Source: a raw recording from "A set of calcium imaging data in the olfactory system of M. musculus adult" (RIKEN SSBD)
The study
Two-photon GCaMP imaging in living adult mice, from sensory neurons to mitral/tufted cells of the olfactory bulb, comparing activity during nasal airflow and during odors at several dilutions.

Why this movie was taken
It is one trial of a concentration series with valeraldehyde, benzaldehyde and blank (no odor) trials. The mouse is tracheotomized, with artificial sniffing, one cycle per 0.6 s (inferred). GCaMP3 reports calcium in mitral/tufted cells, inferred to be dendrites in glomeruli. The odor is valeraldehyde 1:300, read from the file label. Stimulus times are not recorded; onset at about 55 s is inferred from sampled trials of the series, and the offset is unknown. Both panels show the same 509 x 24 µm strip (0.66 µm per pixel, enlarged 3x). Top: fluorescence in gray. Bottom: dF/F against the mean of 48-53 s: black no change, red +30%, yellow +80%, white +150% or more, blue -25%, cyan -50%. There are 207 frames, 0.106 s apart, each the mean of 3 scans, from 48.0 to 69.8 s of a 73 s recording. The dF/F is blurred (4 µm), and motion, bleaching and detector offset are uncorrected.

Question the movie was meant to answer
Does mitral/tufted calcium change around the presumed odor time, and if so where along the strip, in which direction and with what timing?

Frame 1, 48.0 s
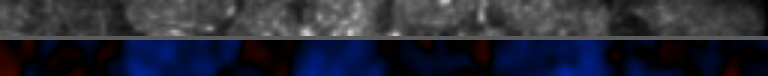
The strip crosses a row of olfactory bulb glomeruli, where axons of sensory neurons sharing one odorant receptor converge and excite mitral and tufted cell dendrites. Those cells carry the output to the cortex, while periglomerular and short-axon cells can inhibit them, so an odor may raise or lower their calcium. GCaMP3 appears to fill the dendritic tufts, which form textured domains roughly 40-80 µm wide separated by dark gaps, probably glomerular borders or vessels.

Because the trachea is bypassed, a pump draws air through the nose about every 0.6 s. In other work, airflow alone excites some sensory neurons mechanically and drives a glomerulus-specific rhythm in the bulb's output cells (PMC12506969), so the bulb can be active without odor. The experiment asks how valeraldehyde, presumably arriving near 55 s, changes that activity.

At this moment, before the presumed odor, the glomeruli are not uniformly at rest. Three of them, the large rounded one, the brightest and a broad one, sit just under a tenth below their own 48-53 s mean, while their neighbors stay near it. Because the dips fill whole glomeruli and spare the gaps, they probably reflect shared dendritic calcium at a low point of ongoing, perhaps sniff-locked, activity. One frame cannot distinguish that rhythm from a slower fluctuation or tissue movement.

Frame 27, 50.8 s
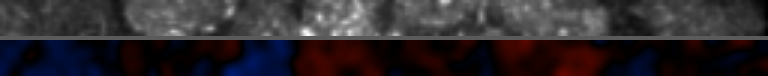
Before the presumed odor, the mitral/tufted dendrites oscillate rather than sit at a steady rest, and each glomerulus keeps its own timing. Averaged over a glomerulus, GCaMP3 swings by only about 5-12% either side of the local mean, but with great regularity: the brightest glomerulus peaks at 48.4, 49.0, 49.6, 50.2 and 50.8 s, once per ventilation cycle. That is strong evidence for sniff locking over slow drift.

The phases differ. The broad glomerulus rises almost together with the brightest one, and the brightest one's neighbor, lying between them, follows about 0.1 s behind. The large rounded glomerulus peaks about a quarter of a cycle before the brightest, and so nearly opposes that neighbor: at 49.4 s it is high while the neighbor is low, at 50.3 s the reverse. Such offsets make uniform tissue movement unlikely. The small domain between the rounded and brightest glomeruli shows hardly any rhythm. Receptor-specific airflow drive, perhaps shaped by periglomerular and short-axon inhibition, probably sets each delay. Any odor response must stand out from this rhythm.

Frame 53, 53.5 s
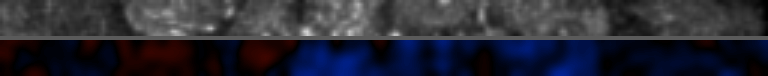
The dendrites are still following the airflow rhythm, and no glomerulus has moved to a sustained new level, as expected before the presumed odor. The brightest and broad glomeruli are raised at 50.8 and again at 52.6 s, then low at 51.7 and 53.5 s, and between those times they complete the intervening cycles, so single inhalations drive them.

The rhythm varies in strength from cycle to cycle. The brightest glomerulus peaks only 5-9% above its mean at 50.8, 51.4 and 51.9 s, then 12-14% above at 52.6 and 53.2 s, falling below its mean between these last two. Airflow-driven sensory input probably varied in strength, or local inhibition did.

The dips need not be active inhibition: because the reference averages whole cycles, calcium clearing between inhalations would also fall below it. The large rounded glomerulus, raised at 51.2 s and low at 52.1 s, keeps its separate phase, leading the brightest by about a quarter of a cycle.

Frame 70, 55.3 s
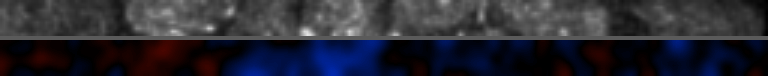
The mitral/tufted dendrites still follow the airflow, one swing per ventilation cycle. The brightest glomerulus is low or slightly low at 53.5, 54.1, 54.7 and 55.3 s, about 0.6 s apart, and raised by about 10-13% at 53.7, 54.4 and 55.0 s.

Its neighbor follows about 0.1 s behind, while the large rounded glomerulus leads, peaking at 53.7, 54.1-54.3 and 54.8 s. The rounded one is therefore out of step with the brightest by about a quarter of a cycle rather than opposing it. One airflow thus probably reaches different glomeruli with different delays, set by receptor sensitivity and perhaps local inhibition.

Nothing sustained has appeared near the presumed odor onset. At 55.3 s the small domain between the rounded and brightest glomeruli dips by about 6%, and the broad glomerulus has recovered from its trough at 55.2 s. Both are small changes within the ongoing variability. Valeraldehyde may not yet have reached the epithelium, or its effect may still be too small to separate from the rhythm.

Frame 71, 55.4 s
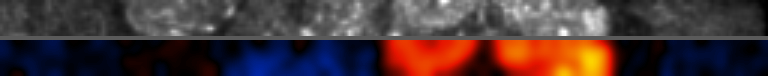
Two adjacent glomeruli have abruptly become strongly active, the first candidate valeraldehyde response. Between 55.3 and 55.4 s, dendritic GCaMP3 in the brightest glomerulus's neighbor climbs from near its mean to about 30% above it on average, and in the broad glomerulus beyond to about 45%. Both far exceed the earlier rhythm of under a tenth, while the narrow border between them barely changes, so a global brightness change is unlikely. In a blank trial of the same strip neither glomerulus jumps.

The jump follows the broad glomerulus's trough at 55.2 s, when it would normally begin to rise, so odor carried by that inhalation probably added to the airflow drive. Sensory neurons whose receptors bind valeraldehyde would then fire together, depolarizing the tufts and opening calcium channels. The broad glomerulus rises most at its far side, to nearly 60%, perhaps where more active dendrites lie.

The response is selective: the brightest glomerulus and the small domain beside it stay about 5-10% low, and the rounded glomerulus and the dim domain at the opposite end change little. Whether the rise persists or returns with each sniff remains open.

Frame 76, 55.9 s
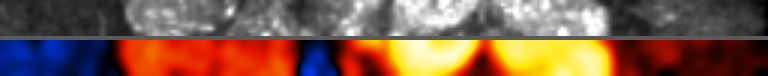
The valeraldehyde response is now strong and spreading through several mitral/tufted glomeruli in sequence. Dendritic calcium in the first-excited glomerulus, the brightest one's neighbor, climbs to about 100% above baseline. The broad glomerulus nears that level by 55.6 s, eases to about 65-70% at 55.7-55.8 s, then rises again to about 97% at 55.9 s. That rebound begins about half a second after the first jump and suggests a second odor-laden inhalation adding to calcium not yet cleared.

Other glomeruli join later: the small domain beside the rounded glomerulus rises at 55.6 s, and the rounded one at 55.7-55.8 s, to roughly 35% above baseline. The rounded one rises when its next airflow peak was due, about one cycle after its peaks at 54.8 and 55.3 s, so the first odor-laden inhalation probably reached its cells too weakly or too late.

The brightest glomerulus splits: its half facing the first-excited one rises by about 20%, perhaps through overlapping dendrites, while the other half, a narrow wedge, stays 7-14% below baseline. The dim far-end domain beyond the rounded glomerulus also falls about 10% below. Lost airflow drive or lateral inhibition could cause these dips.

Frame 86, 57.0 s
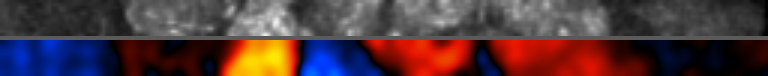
The valeraldehyde response is being redistributed: the mitral/tufted glomeruli excited first are losing calcium, while the small domain beside the rounded glomerulus becomes the most active. That domain jumps from about 35% above baseline at 55.9 s to over 90% by 56.3 s, eases to about 63% at 56.6 s, recovers to 86% at 56.8 s and falls to about 65% by 57.0 s, a sniff-like rhythm on a sustained rise. The first-excited glomerulus falls to about 25%, and the broad one to about 20%, after a rebound to 70% at 56.6 s.

The rounded glomerulus peaks at 55.9 and again, lower, at 56.5 s, one ventilation cycle apart, then returns near baseline. The small domain's fresh rise makes odor withdrawal an unlikely sole cause of these declines; receptor adaptation or growing local inhibition probably contributes.

The wedge and the dim far-end domain stay below baseline throughout, the wedge deepening to about a fifth below, and the rest of the brightest glomerulus loses its brief rise. Lasting beyond one cycle, this favors genuine suppression over a rhythmic trough, by lost sensory drive or lateral inhibition.

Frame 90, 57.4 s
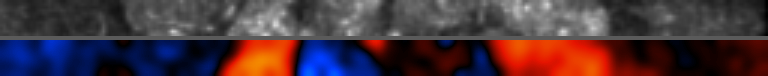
Valeraldehyde input still appears to arrive with the airflow, but the mitral/tufted glomeruli now answer it differently. The broad glomerulus fires again: its dendritic calcium jumps from about 20% above baseline at 57.0 s to nearly 60% by 57.2 s, higher on its far side, and falls to about 33% by 57.4 s. This comes one ventilation cycle after its 56.6 s rebound, and again favors that side.

The first-excited glomerulus, which earlier rose with it, shows only a ripple at 57.0 s and decays from about 25% to near baseline. Loss of odor alone would not explain that split; receptor adaptation or local inhibition specific to this glomerulus probably does.

The small domain beside the rounded glomerulus falls from about 65% to 35% by 57.2 s, then edges up to about 43%, perhaps starting its next sniff. The rounded one slips slightly below baseline. The wedge stays about a fifth below through a further inhalation, strengthening the case for suppression, and the rest of the brightest glomerulus has now joined it, 5-10% below.

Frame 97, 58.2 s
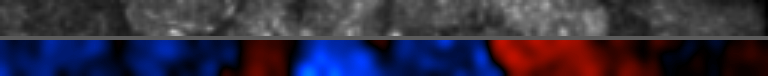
The valeraldehyde response has narrowed to one mitral/tufted glomerulus that still follows the airflow. Calcium in the broad glomerulus falls to just under 20% above baseline at 57.6 s, climbs to about 48% by 57.9 s, and returns to about 16% by 58.2 s. This peak comes one ventilation cycle after the 57.2 s one but is smaller, as expected if receptors adapt, inhibition builds or odor is clearing.

The small domain beside the rounded glomerulus drops from about 43% to near 10% by 57.8 s and shows no clear rebound through 58.2 s, so its small rise at 57.4 s did not begin a sustained new response.

Suppression meanwhile widens. The first-excited glomerulus slips about 9% below baseline, and the rounded one nears baseline at 57.6-57.7 s, then dips again. The whole brightest glomerulus is now more than a fifth below, not just its wedge. Bleaching cannot account for this, because a blank trial of the same strip shows no decline here; lost airflow drive or lasting lateral inhibition is more likely.

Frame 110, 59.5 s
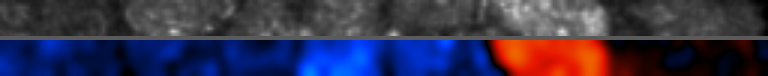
Valeraldehyde has left the strip divided: one mitral/tufted glomerulus keeps firing with each inhalation while those on its one side stay suppressed. In the broad glomerulus, dendritic calcium peaks at about 46% above baseline at 58.4 s and 45% at 59.0 s, with troughs of 12-15% at 58.8 and 59.4 s, and is climbing again at 59.5 s. These swings match the ventilation cycle, exceed its pre-odor rhythm and have held steady since 57.9 s, so odor probably still arrives and its sensory neurons have adapted only partly.

The small domain beside the rounded glomerulus drifts slightly below baseline. The whole brightest glomerulus stays about a fifth below, and the rounded and first-excited ones 10-15% below, with little of their pre-odor rhythm. In a blank trial over the same seconds the brightest glomerulus instead rises slightly, so its suppression belongs to the odor, not to bleaching. Its flattening suggests lost airflow drive. In other work, mitral/tufted suppression nearly always accompanied reduced glutamate input (PMC8059884), which favors weaker sensory release or receptor block over direct lateral inhibition.

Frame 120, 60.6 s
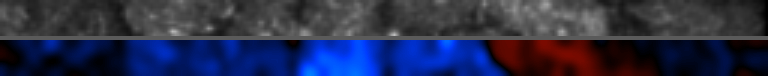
The one mitral/tufted glomerulus still excited keeps taking up calcium with the airflow, so valeraldehyde probably still reaches its receptors. In this broad glomerulus, GCaMP3 peaks at about 41% above baseline at 59.7 s, sinks to about 11% at 60.0 s, climbs to about 43% at 60.3 s, then drops to roughly 9% by 60.6 s. The peaks are one ventilation cycle apart. The latest is close to that at 58.4 s, so adaptation shows little further progress. The final low resembles the 58.8 s trough; whether the response is ending depends on the next inhalation.

The brightest glomerulus stays a fifth or more below baseline and the first-excited one about 15% below, neither rebounding when their excited neighbor does. Their suppression barely relaxes as that neighbor's calcium falls, so it probably does not depend on that glomerulus's moment-to-moment output. Lost sensory drive, or sustained inhibition from a wider network, fits better. The rounded glomerulus nears baseline only briefly at 60.1 s.

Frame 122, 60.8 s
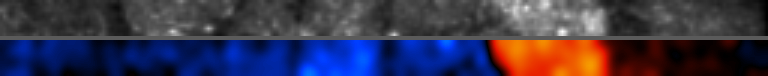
The answer left open at 60.6 s is that the response has not ended: the excited broad glomerulus fires again on the next inhalation. Its mitral/tufted calcium climbs from under 10% above baseline to about 30% at 60.7 s and 44% at 60.8 s, about half a second after the 60.3 s peak, and may still be rising. Valeraldehyde therefore probably still reaches its receptors, and the earlier low was calcium clearing between sniffs.

The tuft brightens almost edge to edge, far less confined to its far side than in the early peaks, and stops sharply at its borders. Dendrites here share one receptor's input; in other work, mitral cells of one glomerulus fire in correlation, and gap junctions between their tufts can help synchronize them (PMC3459005).

The dim domain at the opposite end edges from slightly below baseline to slightly above, which is within its usual rhythm. The brightest and first-excited glomeruli stay suppressed, neither relaxing nor clearly deepening during this new burst, again suggesting lost sensory drive or sustained inhibition.

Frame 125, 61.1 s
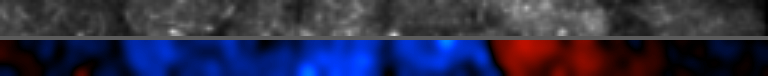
The burst in the excited broad glomerulus has ended, and its mitral/tufted dendrites are clearing calcium before the next inhalation. GCaMP3 was already at its peak at 60.8 s, not still rising as I suggested. It falls only slightly to about 40% above baseline at 60.9 s, then faster to roughly 25% at 61.0 s and 13% by 61.1 s. The level is close to the 60.6 s trough, half a second earlier. The whole tuft falls together, as expected when shared sensory input pauses, channels close and pumps remove calcium; local inhibition may shorten the burst. This trough therefore says nothing new about odor offset.

The brightest glomerulus remains about a fifth to a quarter below baseline and the first-excited and rounded glomeruli also stay low, so their suppression again outlasts their neighbor's burst. The dim far-end domain, however, climbs from modestly below baseline to about baseline over the same frames. Its suppression is therefore probably weaker, perhaps with some airflow rhythm returning in a different phase, though one rise cannot establish that.

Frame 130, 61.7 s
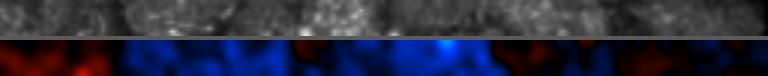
Valeraldehyde's hold on the strip is loosening, as its excitation collapses and some suppressed mitral/tufted dendrites recover calcium. The excited broad glomerulus still answers the next inhalation, but climbs only from about 13% to 19% above baseline at 61.4 s, less than half its 60.8 s peak, then sinks to baseline by 61.7 s, below its recent troughs.

Meanwhile the brightest glomerulus, two places from the rounded one, rises abruptly from about a fifth below baseline at 61.4 s to within 5% of it by 61.6 s and holds there. The rounded glomerulus lifts only slightly at 61.4-61.5 s, while the dim far-end domain crosses baseline and reaches about 7% above at 61.7 s. These near-simultaneous changes of opposite sign fit odor clearance, with sensory drive returning to glomeruli relieved of receptor block or lateral inhibition. One weak sniff cannot by itself fix the offset.

The first-excited glomerulus beside the broad one stays about 16% below, so recovery is selective.

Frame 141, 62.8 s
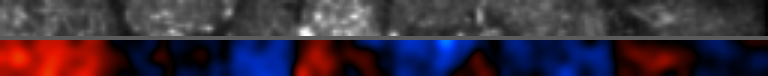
The strip is now in a rebound phase: a group of mitral/tufted dendrites suppressed earlier becomes its most active. Calcium in the dim far-end domain, beyond the rounded glomerulus, jumps to about 15% above baseline by 61.8 s, then climbs unevenly to about 24% by 62.8 s. It stays raised through nearly two ventilation cycles, so this is a sustained rebound, not one swing of the rhythm. Release from lateral inhibition or receptor block as valeraldehyde clears could produce it, though late excitation is also possible.

Elsewhere the airflow rhythm is returning. The rounded and brightest glomeruli rise at 62.1 s, dip at 62.4-62.5 s and recover by 62.6-62.7 s. The broad glomerulus now does the opposite, low at 62.2 and slightly high at 62.4 s, although before odor it rose with the brightest; its own inhalation-driven input is probably weak, leaving rhythmic inhibition or late excitation to show. The dim domain at the opposite end rises to about 15% near the broad glomerulus at 61.9 s, then weakens. None repeats the 40-50% bursts, and the small domain and the first-excited glomerulus, flanking the brightest, remain about 15% below baseline, so recovery is uneven.

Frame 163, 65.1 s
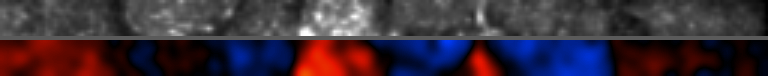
The bulb is back to following the airflow, but its glomeruli now oscillate around shifted levels. In the brightest glomerulus, mitral/tufted calcium peaks every cycle and a little higher each time, 16% above baseline at 63.4 s, 20% at 64.0 s and about 23% at 65.1 s, with lows near baseline between. The rounded glomerulus peaks 6-8% above baseline at 63.2, 63.8, 64.4 and 65.0 s, again about a quarter of a cycle ahead, its pre-odor offset.

The rebound in the far-end domain peaks near 27% at 63.0 s and fades unevenly to about 15%, over seconds rather than within a sniff. Such decay suits lingering release from inhibition, though residual odor remains possible.

The small domain recovers from about 14% to 5% below baseline. The first-excited glomerulus briefly regains baseline at 63.7 and 64.3 s, but with its timing inverted relative to the brightest, and the broad glomerulus sinks to about 13% below with an inverted, shrinking rhythm. Adaptation of their sensory input or persistent inhibition probably contributes; a blank trial shows no such decline, so bleaching does not explain it. The narrow process bordering the broad glomerulus is raised by up to 18%, but movement could mimic this.

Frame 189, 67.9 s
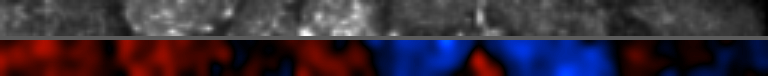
The mitral/tufted glomeruli that still oscillate have settled back into airflow-following activity with their pre-odor phase order. The brightest glomerulus peaks once per cycle, reaching 27-29% above baseline at 66.3, 67.0 and 67.5 s, its strongest rhythm so far. The rounded glomerulus peaks at 8-11% at 66.1, 66.8, 67.4 and 67.9 s, consistently about a quarter of a cycle earlier. The unchanged offset suggests that airflow timing, fixed by receptor and nasal position or by wiring, again dominates.

Lasting shifts remain. The small domain between those two glomeruli recovers from about 6% below baseline to just above it by 67.7 s. The first-excited glomerulus, on the other side of the brightest, sinks to about 12% below and the broad one to about 14% below, and both lose nearly all rhythm, probably through lingering sensory adaptation or inhibition. In other work, glomerular habituation after a longer, 30 s odor reflected adapted sensory neurons (PMC4585128). Bleaching is unlikely, since the brightest rises above baseline and a blank trial shows no decline. The far-end domain fades slowly, from about 15% to 11% above baseline.

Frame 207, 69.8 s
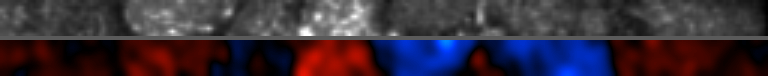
The mitral/tufted glomeruli end the movie divided between those following each inhalation and those left silent. The rounded glomerulus is about 10-12% above baseline at 68.0, 68.6, 69.1 and 69.7 s, and near or slightly below it at 68.3, 68.9 and 69.5 s. The brightest peaks at 68.0, 68.7 and 69.3 s at 14-21%, and is rising again at 69.8 s, so it trails the rounded one by up to a quarter of a cycle and the two often overlap rather than oppose. The dim domain at the opposite end tends to rise with the brightest. Airflow drive, rather than valeraldehyde, probably sets this timing.

The small domain between the rounded and brightest glomeruli rises only once, near 68.8-69.0 s. The dim far-end domain still fluctuates and is nearer baseline at 69.8 s, but one low value cannot show that its rebound has ended.

The first-excited and broad glomeruli stay about 14% below baseline with almost no rhythm. That flatness suggests airflow drive is still lost to sensory adaptation or inhibition; bleaching would not abolish the oscillation, and in a blank trial both keep their level and rhythm.

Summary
Sensory neurons sharing one odorant receptor converge on a glomerulus and excite its mitral/tufted dendrites, which local interneurons can inhibit. Before odor (48.0-55.3 s), airflow drove one calcium swing per 0.6 s cycle, about 5-14% either side of the mean, with a fixed timing for each glomerulus.

At 55.4 s two adjacent glomeruli, the neighbor of the brightest and the broad one beyond it, jumped to about 30% and 45% above baseline. The first-excited one passed 100% by 55.9 s and was below baseline by 58.2 s. The small domain beside the rounded glomerulus exceeded 90% at 56.3 s and faded by 57.8 s. The broad glomerulus kept firing with each inhalation, near 45%, until about 61 s. The brightest glomerulus, at first only in one half, fell a fifth or more below baseline.

From 61.4 to 61.7 s the last excitation collapsed and the brightest glomerulus recovered. The far-end domain then rebounded to about 27% (63.0 s), and airflow rhythm returned on shifted levels through 69.8 s, except in the first-excited and broad glomeruli, which fell nearly silent. Percentages are averages over a glomerulus, and the uncorrected detector offset probably makes true changes larger.

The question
Largely answered. Calcium clearly changes at the presumed odor time, and differently by glomerulus. Between 55.3 and 55.4 s the first-excited and broad glomeruli rise far above their pre-odor range while the border between them barely changes. The small domain, and the rounded one briefly, join within half a second. The brightest glomerulus and the far-end domain fall. At 59.5 s the strip shows one excited glomerulus beside several suppressed ones; by 61.7 s excitation is gone.

A blank trial of the same strip supports an odor cause: it keeps the same rhythm and phases but shows no large excitation, no suppression and no lasting decline, so bleaching explains little. In the blank the brightest glomerulus rises about 13% from about 56 to 62 s, probably because switching the valve changes airflow or carries trace odor; valeraldehyde reverses that to about 22% below. A weaker valeraldehyde trial excites the same two glomeruli first. Changes near 61-62 s in every trial compared, blank included, suggest the stimulus ended then. Exact latency stays unknown without stimulus times, and each condition was compared in a single trial.

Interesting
1. Response signs largely reverse afterward. The two first-excited glomeruli end about 14% below baseline with almost no rhythm, while the suppressed brightest glomerulus and far-end domain rise above baseline (compare 59.5 and 69.8 s). Receptor adaptation could silence the former, and release from receptor block or inhibition lift the latter. In other work, mitral/tufted suppression mostly accompanied reduced glutamate input (PMC8059884), which favors changes in sensory drive. The reversal is fairly certain, its cause is not. Test: image sensory axons or glutamate simultaneously, and block GABA receptors locally.

2. Each glomerulus keeps its own phase: the rounded one leads the brightest by about a quarter of a cycle before odor, after it and in the other trials. After odor, the first-excited and broad glomeruli briefly oscillate half a cycle off their old timing before going flat (62-66 s), which the blank does not show. Loss of their own airflow drive could unmask rhythmic inhibition. The fixed order is nearly certain, the inversion fairly certain, its cause a guess. Test: record airflow, vary its rate, then silence short-axon cells.

3. The broad glomerulus first responds most at its far side (55.4 s) and progressively more evenly by 60.8 s. It may contain unevenly labelled mitral and tufted dendrites that adapt differently, or two abutting glomeruli. Low confidence. Test: volumetric imaging with receptor-tagged axons and cell-type-specific GCaMP.

